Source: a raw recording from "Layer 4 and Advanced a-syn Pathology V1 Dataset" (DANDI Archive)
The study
Alpha-synuclein preformed fibrils, which seed Lewy-like aggregates, were injected into mouse primary visual cortex (V1), and neuronal calcium was imaged there in vivo, in layer 4 at 3-6 months after injection and in another mouse line at a later stage. The file does not say whether this mouse received fibrils or was a control.

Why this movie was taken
It is one of many runs collected to follow neuronal activity over the months after injection; it was not chosen for what it shows and may be uneventful. Live Scnn1a-Cre:GCaMP8s mouse 1157, 5 months after injection, spontaneous activity run (no stimulus described). Two-photon imaging of GCaMP8s, targeted mainly to layer 4 excitatory neurons; it brightens when they fire and does not label aggregates. Left: fluorescence, fixed contrast. Right: same field, dF/F above each pixel's 30th percentile in this clip, 0% (black) to +96% (white); fine speckle is noise, embossed edges are tissue motion. Excerpt of raw frames 2348-2947 of 3000 (10 per s), 4 averaged per frame: 150 frames, 0.4 s apart, 0-59.6 s. Frames rigidly aligned and smoothed; bleaching not corrected. Scale not recorded; orientation may be rotated or mirrored.

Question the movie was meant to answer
What spontaneous calcium activity, if any, do labelled V1 neurons show in this minute, where, and how is it distributed in time and across cells?

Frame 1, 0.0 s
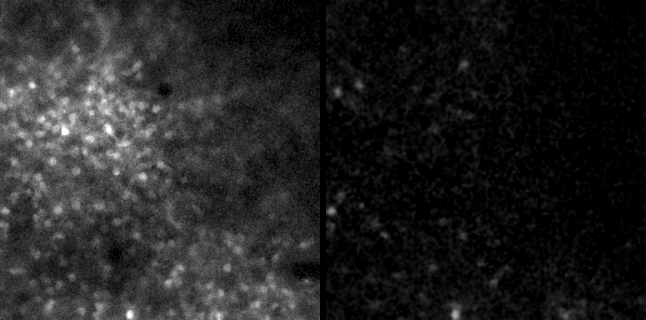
The tissue is primary visual cortex of a live mouse, where Scnn1a-Cre directs GCaMP8s mainly to layer 4 excitatory neurons, the cells that receive much of the thalamic visual input and pass it on to layer 2/3. When such a neuron fires, calcium enters through voltage-gated channels and GCaMP8s brightens within tens of milliseconds, then fades over several hundred, so each 0.4 s frame reports bursts or summed spikes rather than single ones. With no stimulus described, firing should reflect thalamic drive, recurrent excitation and brain state. Alpha-synuclein seeding might alter this activity, but this animal's treatment is unknown and aggregates are unlabelled.

Labelled somata crowd into one dense cluster and a looser group beyond a dimmer zone, while much of the remaining field is faint, probably from uneven expression, depth or overlying vessels. The round dark gaps are probably vessels that exclude the indicator.

At this moment the population is mostly quiet. One soma at the field's edge, within the looser group, is clearly above its own baseline, and a few scattered cells beside the dense cluster are weakly raised. Most bright somata show no dF/F signal, so their brightness reflects resting indicator level, not current firing; steady firing would be hidden in that baseline.

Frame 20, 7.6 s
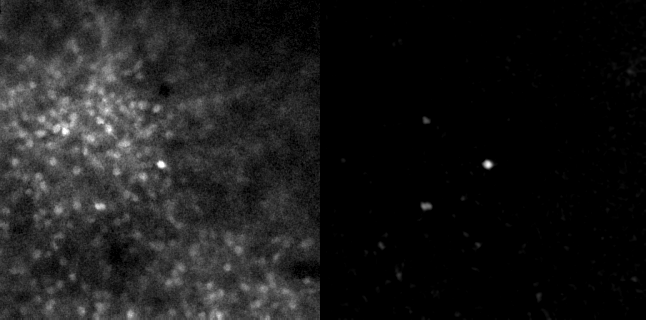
Layer 4 neurons are firing sparsely, one by one or in small groups, and one has entered a prolonged active period. This soma, at the margin of the dense cluster facing the faint zone, rises weakly by 1.6 s, is strong by 2.8-3.2 s and stays high through 7.6 s. GCaMP8s would normally fade within about a second of a burst, so repeated firing is the likeliest reason, though slow calcium clearance in this cell could contribute.

Its neighbours do not follow. The edge soma active at the start declines gradually, losing half its signal by about 5 s and keeping a little until about 7 s. A handful of scattered cells come up together at 1.6-2.4 s, including the brightest resting soma in the dense cluster, and mostly fade by 4 s. Another cluster cell is up from 4.8 s. Two well-separated somata then start within the same 0.4 s at 6.8 s and are already waning at 7.6 s. These small groups could share input, but each leaves most cells silent, so there is no population burst.

The general dimming at 7.2-7.6 s affects the whole field while the resting pattern of somata stays the same, so it is a brightness change rather than a fall in firing; it may hide weaker responses.

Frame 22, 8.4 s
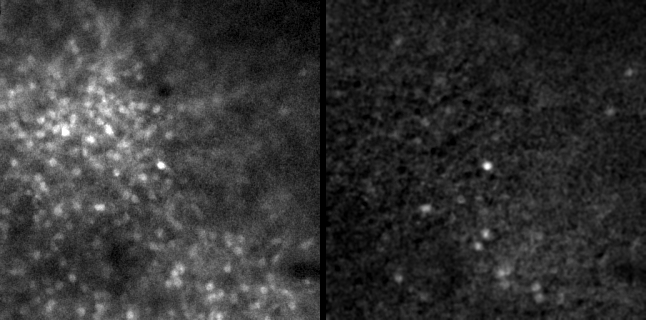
Two layer 4 neurons in the looser group start within the same 0.4 s, the clearest locally coordinated onset there so far. One, on the side facing the dense cluster, is at baseline at 8.0 s and about a third above it by 8.4 s; the other, deeper in the group and set in haze that may include neuropil, rises almost as much. Shared thalamic input or local recurrent excitation could recruit them together. The soma beside the first one is also up, but it had already been moderately active since about 5 s, so it was not recruited now. A few other cells in and around the group are weakly raised. Most neighbours do not join, so this is a sparse subset, not a population burst.

The persistently active soma at the dense cluster's margin stays high, and of the two cells active at 7.6 s one remains up while the other fades.

The background lifts across the whole field, with slight embossing in the dense cluster. The faint zone, which has few labelled somata, lifts at least as much in proportion as the cluster, so a brightness change or tissue movement is likelier than neuropil firing. The discrete, soma-sized increases are better evidence of activity.

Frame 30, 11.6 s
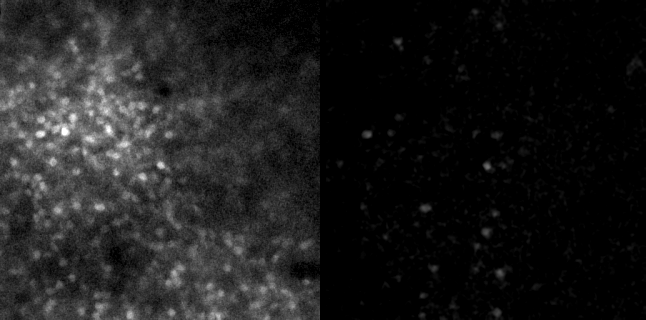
The layer 4 cells active at 8.4 s stay up for seconds rather than firing one brief volley, and by 11.2 s activity has also appeared in the dense cluster. The two neighbouring somata on the side of the looser group facing that cluster remain raised through 11.2 s, and one has nearly faded by about 12 s. A third, deeper in the group, weakens around 10.0 s and then rises again by 10.8-11.2 s, which suggests renewed firing rather than slow calcium clearance.

The persistent margin soma gradually dims but is still above baseline, probably because its firing rate is falling. A soma within the dense cluster, which also fired near 5 s, returns by 10.8-11.2 s, and another on its outer flank becomes clear, along with a few weaker cells. Shared input could link them, but chance overlap is possible in so few cells.

The field-wide lift vanishes by 8.8 s and recurs at 10.8-11.2 s. Such swings scale soma-rich tissue, faint tissue and vessel lumen by nearly the same proportion and leave the resting pattern unchanged, so they probably do not report neuropil or population firing.

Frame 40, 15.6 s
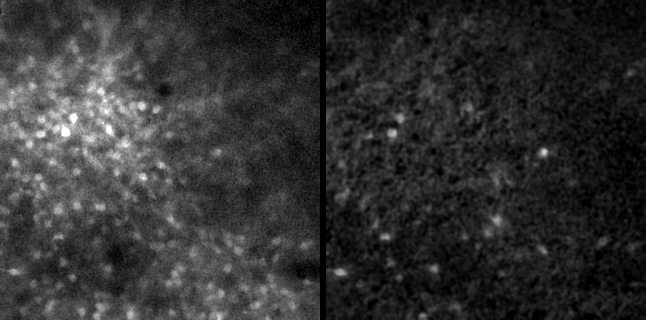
The layer 4 population quietens to a few cells, then a different, scattered set rises almost together. The persistent margin soma is weak at 12.4 s, falls further through 14.4 s and is near baseline by 14.8 s, ending an active period of roughly 12 s. The dense-cluster cells raised at 11.2 s also fade over the next two seconds. One soma at the field's edge beyond the dimmer zone starts alone at 12.4 s and remains raised.

Between 14.8 and 15.6 s, the brightest resting soma and a close neighbour in the dense cluster become active, along with an isolated soma in the faint zone and several cells in the dimmer zone. The faint-zone cell was almost invisible at rest, so darkness there does not mean an absence of labelled neurons. A pair between the cluster and looser group, weakly raised throughout, brightens with surrounding haze, perhaps neuropil.

Shared input could recruit such separated cells. The field also lifts with embossing, so small tissue movement or brighter imaging may exaggerate the synchrony, but the isolated soma rises by about half above its own baseline after the whole-field change is allowed for. The brightest soma also rose near 2 s, which suggests recurrent firing.

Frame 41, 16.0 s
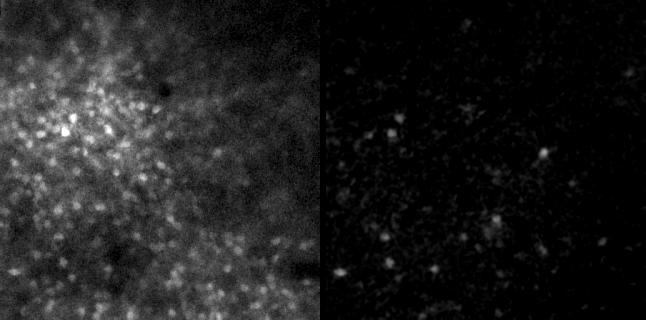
The scattered layer 4 neurons recruited by 15.6 s are still active, and their signal now stands apart from the field-wide lift, which collapses within one frame. The brightest resting soma, its close neighbour and a weaker third cell beside them stay above baseline, as do the isolated faint-zone soma and several cells in the dimmer zone, one of which becomes clearer. This strengthens the case that these cells were firing, because a shared brightness artefact should have disappeared from them too. Their somewhat lower signal could reflect loss of that added background as well as calcium clearance, so it does not show that firing has stopped.

Most of the remaining tissue falls to or below its baseline, even where few labelled cells are visible. A focus or brightness shift is therefore the likelier cause, although GCaMP8s in neuropil could also fade this fast. The hazy pair between cluster and looser group dims but remains raised, so some local activity there probably persists.

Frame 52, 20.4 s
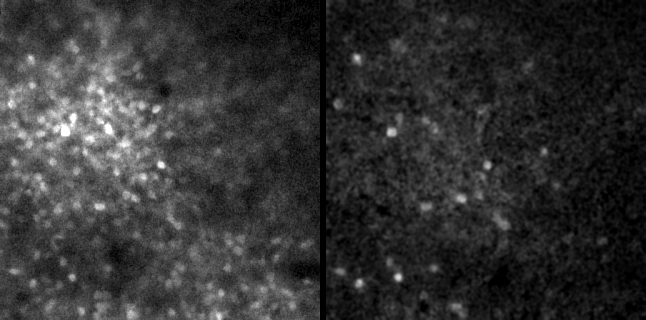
Layer 4 firing passes to a new, widely spaced set that starts nearly in step. The margin soma with the earlier 12 s active period fires again, going from baseline at 16.4 s to the strongest signal in the field by 16.8 s. It stays high through 18.8 s, then declines, so it probably fired repeatedly for a couple of seconds. A cluster cell, another near the margin and one at the far side of the dimmer zone jump within the same 0.4 s, which points to shared input or a common change of state rather than spread from neighbour to neighbour. The cell near the margin weakens by 18.4 s and is clear again at 20.4 s.

In the dimmer zone, one soma fades while its neighbour strengthens from 17.6 s and still stands out at 19.6 s, when the whole field dims. The brightest resting soma falls quiet, then rises for a third time at 20.4 s, supporting intermittent firing. Several peripheral cells come up at 20.0-20.4 s as well, when another field-wide lift may exaggerate their synchrony. The faint-zone soma fades gradually from 17.6 s.

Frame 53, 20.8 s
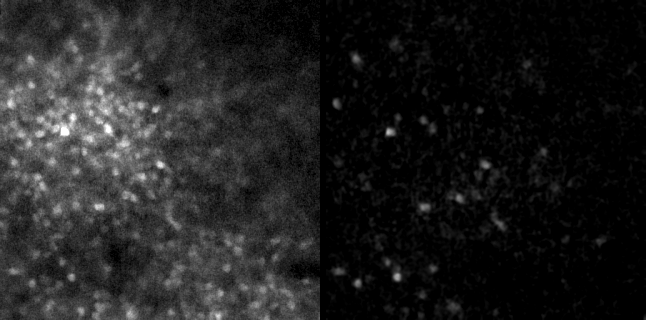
The scattered layer 4 cells that rose by 20.4 s are still active, so this was probably real firing across a wide but sparse set and not just part of the field-wide lift. That lift disappears by 20.8 s, yet the brightest resting soma, the margin cells, the peripheral cells and several in the dimmer zone remain above baseline. One soma on the cluster's flank toward the dimmer zone holds its signal as the background drops, the best evidence here for continued firing. Most others dim, from loss of the added background, calcium clearance or both.

As at 15.6-16.0 s, dispersed activity accompanies a brief whole-field rise and outlasts it. In awake mice, movement can shift the brain and also raise V1 firing through arousal, so one cause might produce both, but no behaviour is shown. Active somata also look slightly displaced or smeared, so small dF/F differences between these frames are unreliable.

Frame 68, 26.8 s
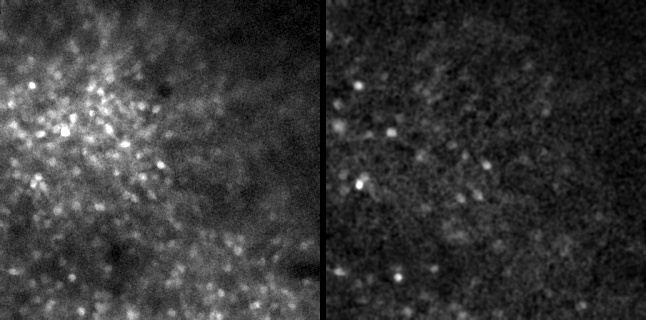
Layer 4 activity narrows to a few recurrently active cells, then new cells join at the dense cluster's outer side. As most of the earlier dispersed set fades, the brightest resting soma is strong at 22.8 s while the margin soma is weaker. By 24.8-25.6 s the margin soma is strong and the brightest soma faint, and at 26.8 s both are raised. These shifting pairings suggest intermittent firing under only partly shared drive. As the margin soma recovers at 24.4 s, two other cells on that side of the cluster rise with it. A dimmer-zone soma also weakens and recovers, while its neighbour falls quiet after 24.0 s.

One cluster-edge soma rises from 25.2 s and is near its full level by 26.0 s, then holds it. A flank soma jumps from near baseline at 26.0 s to the strongest signal in the field by 26.8 s, probably a burst. A cell touching it, raised alone at 24.0 s, is again weakly up, though scattered fluorescence from its neighbour could contribute. Both new signals far exceed the mild background lift at 26.8 s. The field-wide dimming at 22.8 s probably hid weaker responses, so the population was not necessarily that quiet.

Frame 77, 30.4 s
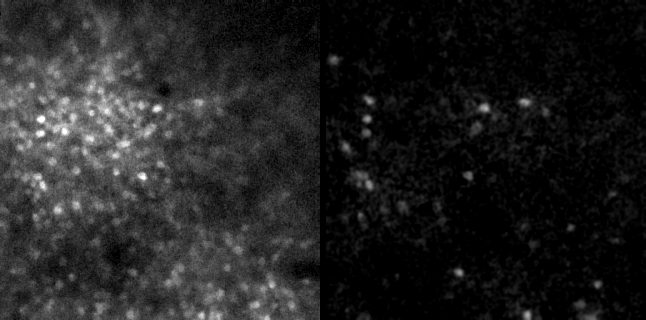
Layer 4 activity passes quickly between close neighbours, most clearly in a trio of touching cells on the dense cluster's flank. The soma that burst at 26.8 s is joined by its partner at 27.2 s and fades. A third cell beside them is strong at 28.8 s and stays up to 30.4 s. Nearby active cells hold position, so this is not one soma shifting. Local excitation or staggered shared drive could produce the order, but one pass does not establish a sequence.

Inside the cluster, a soma strong by 27.2 s and another by 28.0 s stay raised to 30.4 s, while the brightest resting soma falls quiet and the long-active margin soma declines to baseline. The dimmer-zone soma fades after 28.0 s, as several looser-group cells rise within about 0.8 s of one another. The fine pattern of resting tissue, steady until now, changes from about 27.6 s, so a small focus change may contribute to this exchange, including the trio's third cell.

At 30.4 s the field dims, yet a cluster-edge soma that has been building since about 29.6 s and one in the faint zone newly stand out, probably firing.

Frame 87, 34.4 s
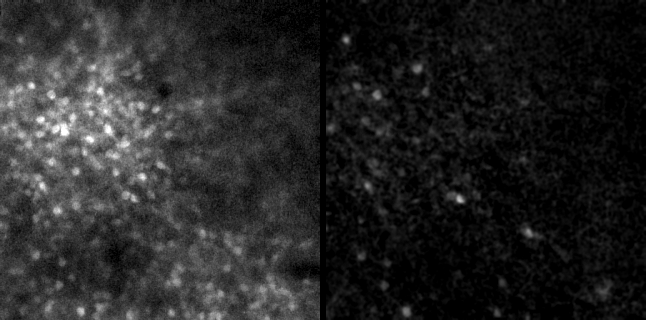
A broad group of layer 4 cells fades at differing rates, mostly by 33.6 s, and gives way to an almost entirely different group. The faint-zone soma keeps rising to a peak at about 31.2 s and then declines steadily over three seconds. The cluster-edge soma holds its level until 32.0 s and then falls, while a looser-group soma starts falling about half a second before it. Separate peaks and gradual declines are what firing that slows or stops, followed by calcium clearance, would produce, and they strengthen the case that these cells fired. The tissue's fine texture also changes near 33 s, so a small focus shift may have hastened the final loss and helped reveal some of the next group.

The best candidate for new firing is a touching pair on the cluster's flank toward the dimmer zone, only hazily raised at 33.2 s and strong by 33.6 s. At 34.4 s one stays bright while its partner fades, which a field-wide change would not predict. One outer-side soma remains raised, weakly at times, throughout. Several scattered cells newly up at 34.4 s could reflect firing or focus.

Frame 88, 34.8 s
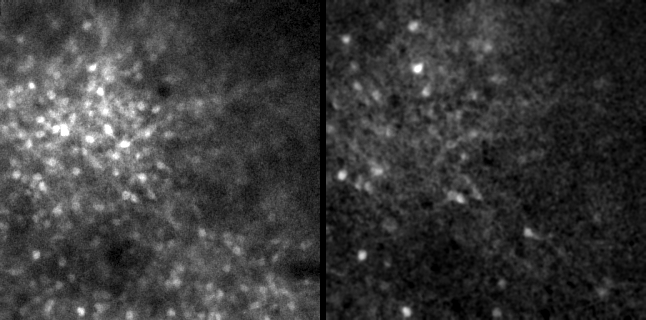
Several separated layer 4 neurons become more active within 0.4 s, while others fall, so firing is being redistributed rather than rising everywhere. A soma on the dense cluster's margin, already raised at 34.4 s, becomes the strongest signal in the field. One cell beyond that margin and another on the cluster's flank rise from near baseline, and a faintly raised dimmer-zone soma becomes strong. Probably each has fired a burst, under shared input or by coincidence.

The tissue background lifts too, most clearly in and around the dense cluster, with distorted fine texture, so a focus shift may add to these rises; local neuropil activity is also possible. Against a purely field-wide cause, one cluster soma fades as its surroundings brighten, and the brighter cell of the touching flank pair weakens while its partner strengthens slightly. A looser-group soma facing the cluster holds its signal, so it probably remains active.

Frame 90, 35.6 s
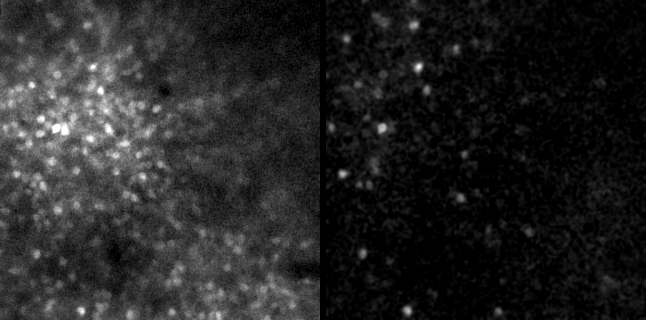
A soma in the dense cluster, touching the brightest resting one, becomes newly active. It is indistinct at 34.8 s, moderate at 35.2 s and among the strongest signals by 35.6 s. It rises while the tissue around it darkens, so a burst or continued firing is much likelier than a brightness shift. The brightest resting soma itself shows little change, so even adjacent layer 4 cells are not driven together here.

Most cells raised at 34.8 s outlast the background lift, which collapses over these 0.8 s; this supports firing behind much of that rise. The margin soma stays strong but declines, and a cell just inside it peaks at 35.2 s. An outer-flank cell also stays up. The dimmer-zone soma weakens, as does the looser-group soma facing the cluster, while one of the touching flank pair persists and its partner fades. Falling calcium is likely, but loss of background also lowers their signal.

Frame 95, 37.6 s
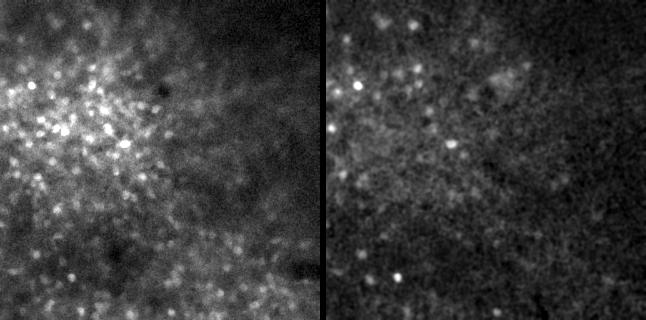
Layer 4 firing moves to four widely separated neurons that strengthen one after another while the previous active cells wane. A soma on the dense cluster's side away from the faint zone, weakly raised at first, climbs from 36.4 s and stays strong from 36.8 s. A second, at the cluster's outermost edge in the field, builds over the same second and is as strong by 37.2 s. A dimmer-zone soma emerges at 36.8 s and is among the strongest by 37.6 s, when a soma on the cluster's side facing the faint zone also becomes strong. Each far exceeds its surroundings, so bursts are likely; the stagger argues against one synchronous drive. Meanwhile the soma touching the brightest resting one fades into the background after 36.4 s and the margin soma weakens, as expected when firing stops and calcium clears.

Background over the cluster rises at 36.4 s and, unlike earlier brief lifts, persists to 37.6 s. Neuropil activity could sustain it, but a brightness change or slight focus shift also fits. The hazy patch appearing beside a probable vessel is equally ambiguous.

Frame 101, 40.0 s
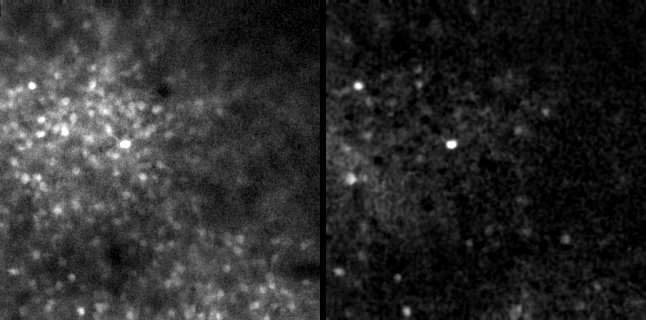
Two layer 4 neurons lose their signal and regain it together while a third fades for good, so tissue movement and real firing are mixed here. The soma on the cluster's side facing the faint zone and the one on the opposite side are strong at 38.0 s, weaker at 38.4 s and nearly lost at 38.8 s. Both return from 39.2 s and are strong by 39.6 s. At 38.8 s other somata briefly stand out, and soma-sized spots drop below baseline, so a focus shift probably caused much of the dip. The soma facing the faint zone returns well above its earlier level and holds to 40.0 s as the field darkens, which suggests a renewed burst.

The dimmer-zone soma strong at 37.6 s weakens from 38.4 s and does not recover, probably because firing stopped and calcium cleared. A neighbour there becomes clear at 39.2 s and remains raised. An outer-flank cell appears at 40.0 s with a hazy surround, so firing and focus are hard to separate there.

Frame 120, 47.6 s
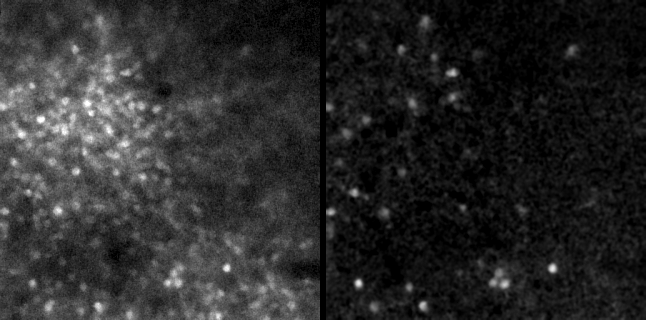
Layer 4 activity ebbs in the dense cluster, then rebuilds in a different set of cells, with the looser group leading. The margin soma facing the faint zone stays strong to 41.2 s, is weaker by 42.4 s and nearly lost by 45.2 s, as expected when repeated firing ends and calcium clears. By 44.0 s few cells stand out, although field-wide dimming in most frames from 42.4 to 45.2 s probably hides weak responses.

One looser-group soma, already clear at 42.4 s through that dimming, is joined by a close neighbour by 44.4 s and a third by 47.6 s. Local excitation or shared input could recruit such a cluster stepwise. Another soma there rises from 44.8 s and is the strongest signal by 46.4 s, probably from a burst, while a dimmer-zone cell builds from 43.2 s to a peak near 46 s and stays up. Both outlast the background lift at 46.4 s.

Within the dense cluster, one soma jumps to a strong signal at 46.8 s, again probably a burst, and it is still up at 47.6 s with several others and one in the faint zone. The tissue's fine pattern is steadier from about 43 s than during the preceding seconds, so most of these rises are more likely firing than focus.

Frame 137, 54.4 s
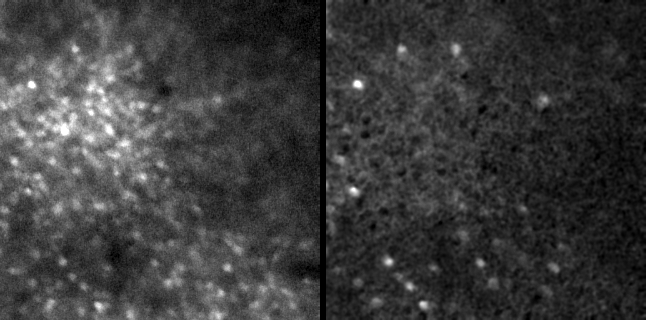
Layer 4 firing moves from the looser group's trio to single cells in the dense cluster and around the looser group, which start at different times. The trio fades out of step: one cell weakens from 48.4 s, another declines steadily, and the third peaks at 49.2 s. By 51.2 s all are faint, as when drive ends and calcium clears, but the third rises again modestly at 52.8-53.6 s. One cluster soma becomes active at 49.2 s, stays raised past 52.0 s, then fades slowly. Two somata on the cluster's edge farthest from the looser group follow: one is strong by 51.2 s, the other builds to 53.2 s. A third, on the side away from the faint zone, emerges by 52.0 s and is the strongest in the field at 54.4 s. All three stand out at 53.2 s as the background collapses, so firing is likelier than a brightness shift. A soma close to the fading trio jumps at 50.8 s and stays up, and another between the groups peaks at 52.0 s.

A soma on the flank toward the dimmer zone stays raised throughout, with peaks at 48.0 s and again at 52.0 s, probably two rounds of firing. A different faint-zone cell is sustained from 51.2 s. At 54.4 s, embossing and soma-sized dips suggest movement, but the dimmer-zone soma that is newly clear has been building since 53.6 s, so it is probably active.

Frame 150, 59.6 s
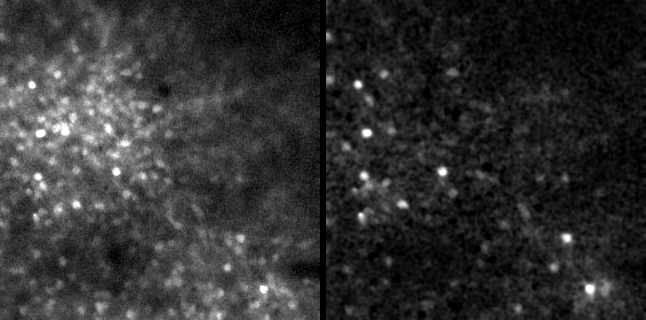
Layer 4 neurons now produce the broadest coordinated episode of the clip: about twenty cells become active, most within 0.8 s at 55.2-55.6 s, and the group then disperses over the next three. By 55.2 s the brightest resting soma, another cluster cell and several on the flank facing the looser group are up. By 56.0 s more join, including a soma near the brightest one, cells between the two groups and one or two in the faint zone. Shared thalamic input or arousal, amplified by recurrent excitation, could recruit them this quickly. Tissue texture also changes from about 54.8 s, so focus may add to the onset; the loss of several dimmer-zone cells then is gradual and began earlier.

The decay differs between cells, which favours firing: flank cells fade by 58.8 s and the brightest soma is nearly at baseline by 59.6 s, while its neighbour stays strong, probably still firing. The cluster-edge soma strongest at 54.4 s remains active throughout.

A looser-group soma builds from 57.2 s and stays strong to the end, and another appears at 59.6 s, probably fresh bursts. At 58.8 s several cells on the cluster's outer flank, and one inside the cluster, also step up within 0.4 s. This coincides with the most abrupt change in the tissue's fine pattern, so a focus shift may explain part of that second exchange.

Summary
Layer 4 excitatory neurons in V1 combine thalamic input with local recurrent excitation. GCaMP8s reports their spikes as calcium rises, so at 0.4 s per frame mainly bursts and sustained firing show. Over this minute the labelled cells fired sparsely in shifting subsets. The first frames were nearly quiet. One margin soma was active from about 2.4 to 14.4 s and again, with varying strength, from 16.8 to about 27 s. Small groups started nearly in step at 1.6-2.4, 6.8, 8.4, 15.2-15.6, 16.8 and 20.0-20.4 s. From 24 to 30 s activity passed between close neighbours on the dense cluster's flank. From 36.4 to 37.6 s four widely separated neurons strengthened in turn. A looser-group trio built up from 42.4 to 47.6 s and was faint by 51.2 s, while cluster cells and others started singly. The broadest episode, about twenty cells, began mostly at 55.2-55.6 s, then dispersed by about 58.8 s. Whole-field lifts and dimming recurred throughout without changing the resting pattern of somata, so they are mainly brightness changes. The fine pattern itself changed at about 27.6-31, 38-42 and 54.8-58.8 s, when focus or movement probably explains some onsets and losses.

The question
The movie answers this partly. Labelled neurons clearly show spontaneous activity: discrete soma-sized rises appear in the dense cluster, its margins, the looser group and the dimmer zone, and occasionally in the faint zone (from 15.2, 30.4, 51.2 and 55.2 s, for example). Activity is sparse at most moments, lasts from about a second to 12 s per active period, and is unevenly shared: some somata recur while many never clearly rise. Most starts are staggered or confined to two to four cells, and no burst recruits the whole population. The first 26 s, when the fine pattern was stable, give the most reliable picture. Exact synchrony and cell counts later are uncertain, especially at 27.6-31, 38-42 and 54.8-58.8 s. Nothing here can be attributed to alpha-synuclein, since treatment is unknown.

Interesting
First, calcium signals here outlast the indicator. After abrupt onsets they typically took about 1.6 s to fall by half, and the margin soma stayed up for about 12 s, whereas jGCaMP8s signals in fly visual neurons fall by half in about 0.2 s [PMC10060165]. Slow declines are not peculiar to the margin soma, and they also occur in another run from this mouse (about 2 s) and in another mouse (about 1 s), so firing that tapers off is the simplest explanation. Impaired calcium clearance is possible but weakly supported: fibril-seeded mice in another cortical area showed more spontaneous activity and synchrony but unchanged transient kinetics, measured with a slower indicator [PMC8643497]. Targeted electrical recording during imaging, followed by phospho-synuclein staining of the same cell, would test this.

Second, dispersed cells rose with field-wide lifts at 15.6 and 20.4 s and outlasted them at 16.0 and 20.8 s. Onsets in the stable first 26 s tended modestly to fall in brighter frames, but lifts at 4.4 and 10.8 s brought no comparable recruitment, and four cells started together at 16.8 s without a marked lift. Arousal or locomotion could drive both firing and brain movement, and axial brain shifts of several micrometres occur in behaving mice [PMC7318612]. Confidence is low; pupil and running measurements, with a calcium-independent fluorophore to track motion, would separate them.

Third, neighbours overlapped in activity in the looser-group trio (42.4-51.2 s) but fired more in turn in the flank trio (26.8-29.6 s). This could reflect differing local connections or inputs, though the flank sequence overlaps a change in the tissue's fine pattern. Confidence is low from single passes; correlations across the full run, repeated sessions and single-cell optogenetic stimulation could test for reliable local coupling.

